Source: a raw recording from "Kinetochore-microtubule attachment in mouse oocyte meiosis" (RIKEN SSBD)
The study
The authors examine how kinetochore-microtubule attachments are regulated in space and time during meiosis in mouse oocytes, including the roles of chromosome stretching, kinases and phosphatases.

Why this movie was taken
It is one of several live recordings of oocytes expressing an outer and an inner kinetochore marker, some over about 30 min and others over the first hours of meiosis I. The folder says meiosis II, although the archive's title says meiosis I; the exact stage at the first frame is not recorded. The meaning of "Nuf" in the file name is not explained, and no drug or other treatment is stated. Left: confocal fluorescence, maximum projection of 30 planes 0.5 µm apart; green, Hec1-mEGFP (outer kinetochore); magenta, tdTomato-CENP-C (inner kinetochore); overlap looks white. Right: transmitted light, middle plane only. 0.060 µm per pixel, field 27 µm; 31 frames about 1 min apart, 0 to 29.9 min. Sixteen frames are missing and black. Depth is lost in the projection; whole-field jumps are probably microscope re-centring; bleaching is uncorrected, so dimming is not necessarily biological.

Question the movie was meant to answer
How are the inner and outer kinetochore markers arranged relative to each other, and do their positions change over about 30 min? (Inferred from the markers and file name.)

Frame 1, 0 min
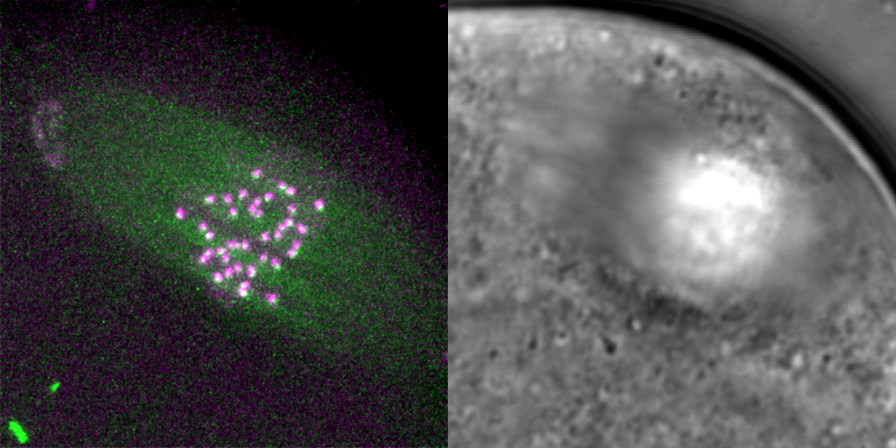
This is a mouse oocyte holding its chromosomes on a barrel-shaped spindle beneath the cortex. Each chromosome attaches through kinetochores: CENP-C sits on centromeric chromatin in the inner layer, and Hec1, an Ndc80-complex subunit, binds microtubule ends in the outer layer. Under tension, the outer layer is normally displaced poleward of the inner one, so the offset between markers, and the distance between paired kinetochores, report on attachment and pulling. The movie asks whether this arrangement holds over half an hour.

Roughly 40 kinetochores occupy the middle of the spindle, a number that fits 20 chromosomes in either meiosis I or II. Both proteins are loaded on essentially all of them. Apart from a shift of about 0.1 µm shared by all kinetochores, probably channel misalignment, Hec1 lies on average about 0.05 µm poleward of CENP-C in each half of the group. That is the arrangement expected of kinetochores facing opposite poles, though it does not prove correct attachment. Diffuse Hec1-mEGFP outlines the spindle. The kinetochores spread about 7 µm along its axis, with a few outliers. Stretched meiosis I bivalents would give such a spread, since sister centromeres in meiosis II stand only about 1.6 µm apart (PMC6680117), but prometaphase, incomplete alignment or a tilted plate could add to it. A haze of CENP-C around the kinetochores probably marks the chromosome bodies. In transmitted light, the bright sphere overlying the chromosomes is probably an inclusion, perhaps an oil drop from injection, because other oocytes of this set carry similar spheres well away from their chromosomes. A faint CENP-C-positive ring at one spindle end probably marks the pole. The bright Hec1 rods outside the spindle resemble the cytoplasmic Hec1-mEGFP filaments of those oocytes, so they are probably excess tagged protein.

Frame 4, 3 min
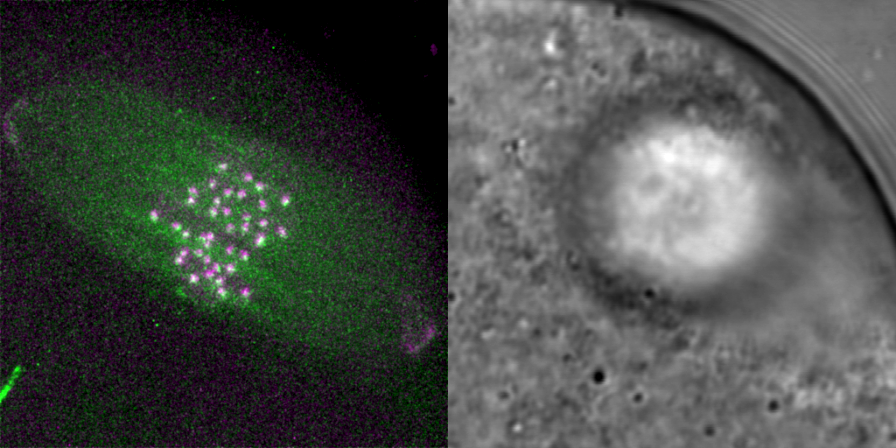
Over these 3 minutes the spindle holds steady, with the kinetochores keeping their positions relative to one another and spread along the axis about as before. The outlying kinetochores, the pole and the cell edge all shift together by about 2 µm, so this is recentring or whole-oocyte drift rather than chromosome or spindle transport.

The shift brings the second pole into view, marked by another faint CENP-C-positive crescent, which supports reading the first ring as a pole. The spindle is bipolar and about 27 µm long, with the chromosomes near its midpoint, so opposing forces are probably roughly balanced even though the plate is broad. CENP-C is normally centromeric, so the polar signal may be a minor or nonspecific pool, and it shows weakly in the Hec1 channel too.

Hec1-mEGFP now shows faint streaks along the axis near the kinetochores. Longer bands may be microtubule bundles, while a short streak at the spindle margin could equally be one of the Hec1 rods seen in the cytoplasm. Both proteins stay on the kinetochores, with Hec1 still slightly poleward of CENP-C on average in both halves, and no anaphase separation is seen. The bright sphere in transmitted light changes texture but stays about 2 µm off-centre from the kinetochores, as expected of an inclusion at another focal level.

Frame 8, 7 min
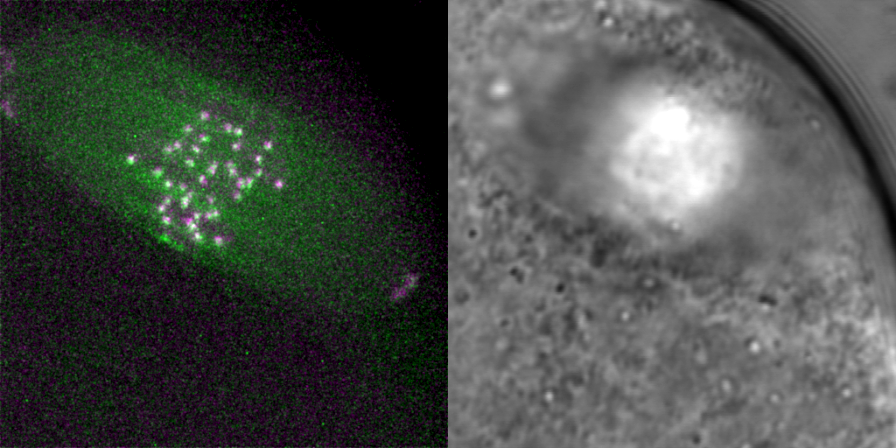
The kinetochores are being repositioned slowly inside a spindle that otherwise holds steady. The outlying kinetochores on either side of the plate drift apart along the spindle axis, from just under 8 to about 9 µm. The gap widens gradually through the interval, by roughly 0.7 µm toward each pole relative to the kinetochores between them. Most others keep their arrangement, so this is local movement and not anaphase, probably individual chromosomes responding to imbalanced microtubule forces. Nothing here shows that the two are a pair, and tilt could contribute.

The spindle stays about 27 µm long and moves with the cell edge, again indicating stage or oocyte drift. Hec1 and CENP-C remain together at nearly every kinetochore, with Hec1 on average slightly poleward in each half and no lasting change in that offset. A Hec1-mEGFP streak about 1 µm long persists at the spindle margin from 4 to 7 min, without CENP-C and just outside the kinetochore group. It is therefore real signal, either a short microtubule bundle or a small Hec1 rod resting against the spindle. The bright sphere in transmitted light looks smaller along with an altered cortex, which fits refocusing of an inclusion and says nothing about chromosome compaction.

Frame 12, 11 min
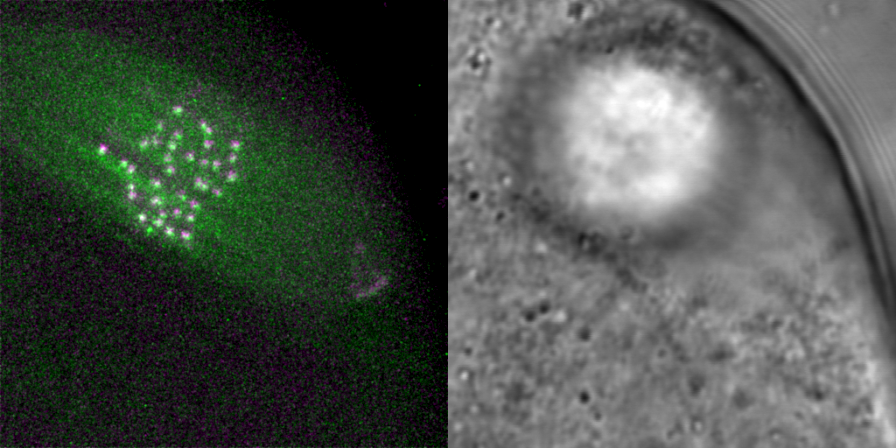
One of the two outlying kinetochores has returned toward the plate. The gap between the outliers stays near 9 µm at 8 min, then falls to about 8 µm by 11 min, mostly because the one facing the visible pole moves back roughly 1 µm relative to its neighbours; the opposite outlier keeps its place. The earlier separation was therefore at least partly reversible, which fits a chromosome being repositioned and argues further against anaphase. Spindle tilt could contribute to the apparent distance, and the turning point was not recorded.

A diffuse Hec1-mEGFP streak now runs along the axis through the remaining outlier and beyond it toward the pole, probably a microtubule bundle holding it. It differs from the short, compact streak at the spindle margin, which may be a Hec1 rod, so Hec1 probably appears both on spindle fibres and in separate bodies. Hec1 and CENP-C stay together, with Hec1 still slightly poleward on average in both halves.

The visible pole broadens into a crescent at an almost unchanged distance from that outlier, so this half-spindle keeps its length and the pole has probably tilted.

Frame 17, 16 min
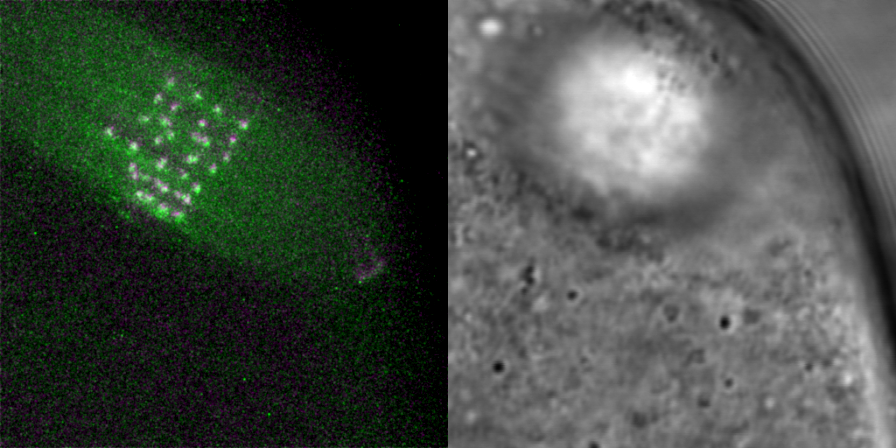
The plate keeps drawing in slowly along the spindle axis. The kinetochore that had strayed toward the visible pole continues its return, so its gap to the opposite outlier falls from about 8 µm at 11 min to 7.6 at 12 min and about 7.2 at 16 min, and the whole group shortens from about 7.6 to 6.9 µm. Identity is less certain across the unrecorded minutes from 12 to 16 min, when short excursions would also have been missed. By 16 min the kinetochore farthest from that outlier is a different one, nearer the cortex. The change extends the earlier return and argues further against poleward separation. The remaining outlier still lies about 1.5 µm beyond its neighbours, so it has not joined the plate.

That outlier is still about 18 µm from the visible pole, so this half-spindle keeps its length and the forces on it are probably near balance. The Hec1-mEGFP streak through the outlier is no longer clear by 16 min, while signal remains at the spindle margin. The bundle may have remodelled or simply tilted or dimmed, so this does not show detachment.

Hec1 and CENP-C remain together at kinetochores, with Hec1 still slightly poleward on average in both halves. Granules now overlap the bright sphere in transmitted light, which fits an inclusion lying among the cytoplasm and not the chromosomes themselves.

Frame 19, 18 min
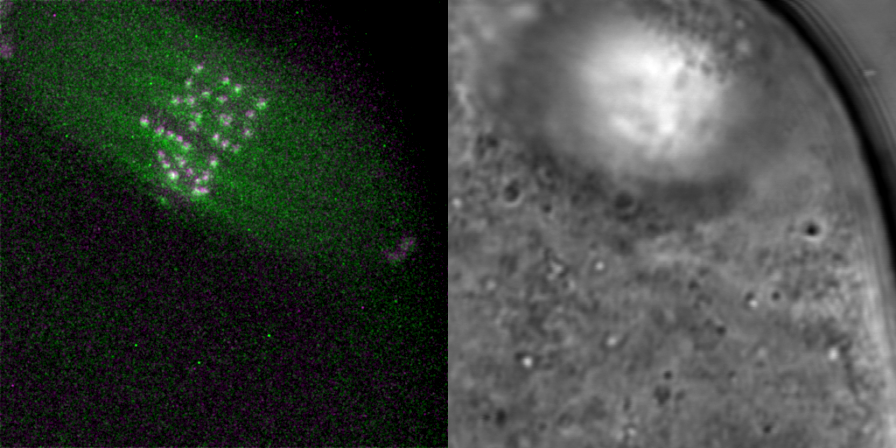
The chromosomes are being drawn together along the spindle axis, so the plate becomes visibly tighter. The whole kinetochore group shortens from about 7 to 6 µm, and the kinetochores between the edges close up as well. At the edges, the outlier moves in about 0.5 µm next to the kinetochores beside it, and the opposite edge shifts roughly 0.7 µm away from the visible pole. This extends the earlier return movement and supports continuing alignment, perhaps through polar ejection forces or kinetochore microtubules changing length, neither of which is visible here.

The far pole is back in view and the spindle is still about 27 µm long, with the kinetochores near its midpoint and spread almost as widely across the spindle as before, so stronger tilt is an unlikely explanation. A roll about the axis could still explain why kinetochores now appear in different rows. Chromosomes, pole and cell edge also share a drift of about 2 µm, not spindle migration. Hec1 and CENP-C stay together on the kinetochores, but the average poleward offset of Hec1 is not detectable in this frame. Lower tension is possible, but one frame with offsets this small cannot establish it.

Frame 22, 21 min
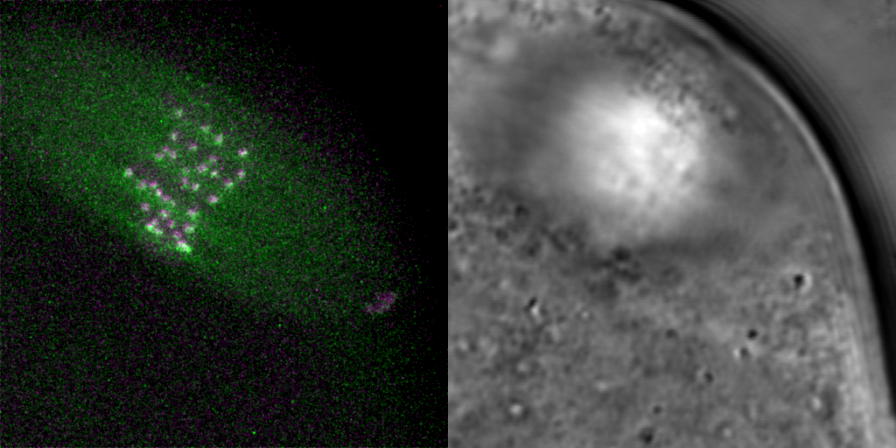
The spindle now holds the tighter chromosome arrangement it reached by 18 min. The kinetochores still span about 6 µm along the axis, so the plate neither spreads again nor tightens further. The former outlier also remains about 17 µm from the visible pole, which suggests that poleward and anti-poleward forces are close to balance. No group of kinetochores moves toward a pole, so there is still no sign of anaphase.

Kinetochores, pole, cell edge and cytoplasmic granules all shift together by about 3 µm, again indicating oocyte drift or recentring rather than spindle migration; it also explains why the far pole is out of view. The group keeps nearly the same width across the spindle, with some rows rearranged, probably by a slight roll or local chromosome shuffling. Hec1-mEGFP looks stronger and more elongated at the kinetochores on the cytoplasmic margin, possibly overlapping kinetochores, adjoining fibres or a Hec1 rod. Elsewhere it stays beside CENP-C, and any poleward offset of Hec1 is still too small to be sure of.

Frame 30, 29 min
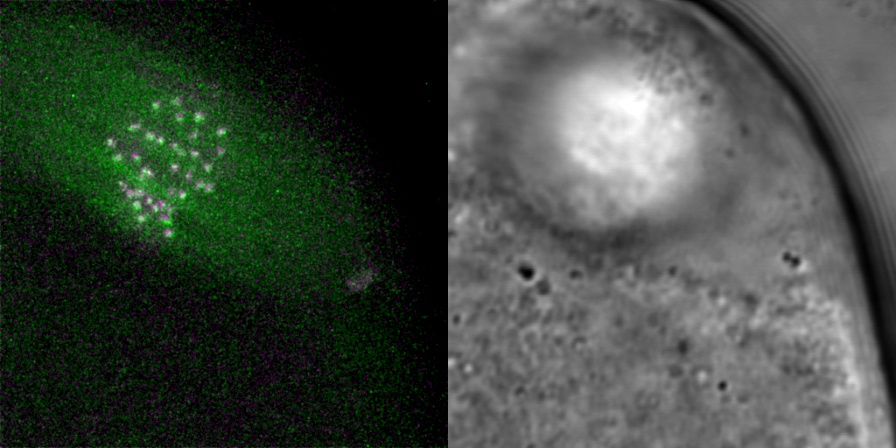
The spindle approaches the end of the half hour still holding its chromosomes near the middle, with the compact arrangement reached by 18 min largely kept and no sign of anaphase. The kinetochores span about 6 to 6.5 µm along the axis at 21, 24 and 29 min, and the former outlier remains about 17 µm from the visible pole, so alignment has not clearly advanced or reversed. Opposing forces probably remain close to balanced.

Within this stable span, kinetochores near the cytoplasmic margin gather into a tighter group while the others keep a looser pattern. This is perhaps local chromosome shuffling, but a slight spindle roll could produce it in projection.

The elongated Hec1-mEGFP signal at that margin resolves into an ordinary kinetochore-sized spot by 29 min. It was therefore transient, fitting overlapping kinetochores or a short-lived fibre better than lasting Hec1 enrichment. Hec1 and CENP-C remain together, and Hec1 is again clearly poleward on average in both halves by 29 min, so any earlier weakening did not last. This indicates maintained kinetochore organisation, though not correct attachment. CENP-C dims on the spindle and in the cytoplasm, which fits bleaching, while the pole stays clearly marked.

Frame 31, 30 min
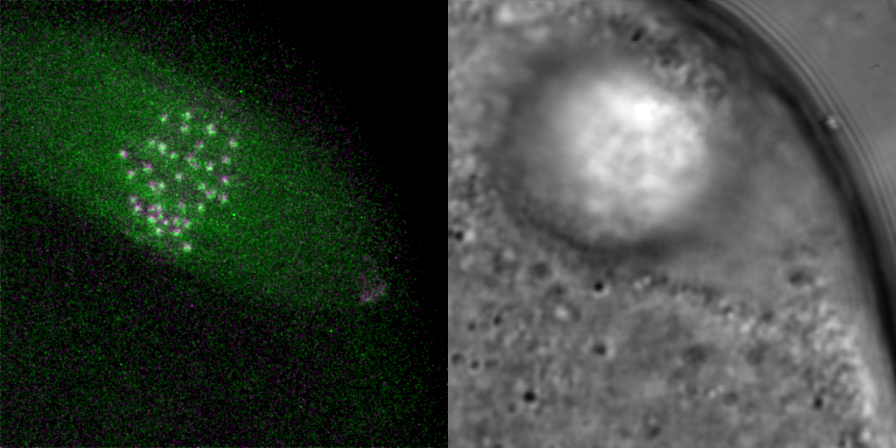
The spindle ends the recording still holding its chromosomes near its middle, with no sign of anaphase. Over this last minute the kinetochores keep nearly the same pattern, including the tighter group at the cytoplasmic margin. They and the visible pole shift together by about 1 µm, which is again drift or recentring rather than chromosome transport. The half-spindle therefore keeps its length, and opposing forces probably remain close to balanced.

The polar CENP-C signal stays as strong as a minute earlier, and its crescent shape probably reflects pole tilt. The altered granules in transmitted light fit a different focal level.

Hec1 and CENP-C remain side by side at the kinetochores, and Hec1 still lies slightly poleward of CENP-C on average in both halves, much as at the start. Across the half hour, individual chromosomes made small adjustments and the plate became somewhat more compact, while kinetochore organisation persisted. Stretching within single kinetochores would need three-dimensional measurements of identified pairs, and this view does not establish correct attachment.

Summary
This oocyte holds its chromosomes on a bipolar spindle through kinetochores, in which CENP-C marks the inner layer on centromeric chromatin and Hec1 the outer, microtubule-binding layer. At 0 min, about 40 kinetochores, nearly all carrying both proteins, occupy a broad zone midway along a spindle lying close to the cortex. Both poles come into view by 3 min, showing a spindle about 27 µm long.

The outlying kinetochores then move apart, from just under 8 µm at 3 min to about 9 µm by 7 min, and close again to about 8 µm by 11 min and 7 µm by 16 min. Between 16 and 18 min the whole group tightens along the axis from about 7 to 6 µm, and it spans about 6 to 6.5 µm to 30 min. These are projected distances, and crowding makes identities uncertain across gaps. Individual chromosomes probably adjust to shifting microtubule forces while the spindle stays balanced. Its whole-field shifts are drift or recentring, accompanied by the cell edge. No anaphase occurs, and the plate never becomes thin.

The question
The movie answers largely, but only on average. Hec1 and CENP-C remain together, overlapping or side by side, at nearly every clear kinetochore from 0 to 30 min. A shift of about 0.1 µm shared by all kinetochores, probably channel misalignment, hides the arrangement by eye. Beyond it, Hec1 lies poleward of CENP-C by roughly 0.04 µm in each half of the group, at about three quarters of the kinetochores away from the equator. The effect is greatest along the spindle axis and absent across it, and the three other oocytes of this 20–30 min set show it too. It is similar at the start and end. It looks weaker at 18–24 min, around the tightening, but this rests on three frames picked out afterwards. Kinetochores themselves change place modestly: they spread by 7 min and are closer together from 18 min.

The movie does not establish how far any single kinetochore stretches. The offsets are under a pixel on average, depth is projected away and pairs cannot be identified. Correct attachment and meiotic stage therefore remain unproven.

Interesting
1. CENP-C-positive rings or crescents mark the poles throughout, as in other oocytes of the set. I am fairly confident of their location, but the signal also shows weakly in the Hec1 channel, so it may be nonspecific binding or autofluorescence. Endogenous CENP-C staining with pericentrin, plus tdTomato-only and uninjected controls, would test this.

2. Hec1-mEGFP fills the spindle and also forms bright rods outside it (0–5 min). Other oocytes of the set carry long cytoplasmic Hec1-mEGFP filaments, so the short streak at the spindle margin (4–12 min) may be a rod of excess protein, while the diffuse streak through an outlying kinetochore at 11 min is more likely a fibre. Tubulin co-imaging, cold treatment and lower expression would help.

3. The kinetochores stay broadly spread on a steady bipolar spindle. Similar spreads in the other oocytes favour stretched meiosis I bivalents over a failure peculiar to this one, and sister centromeres in meiosis II stand only about 1.6 µm apart (PMC6680117). Incomplete alignment, tilt or an unstated perturbation remain possible; Nuf2 is Hec1's known partner, but linking "Nuf" to it is a guess. Chromosome labelling and three-dimensional pair tracking would separate these explanations.

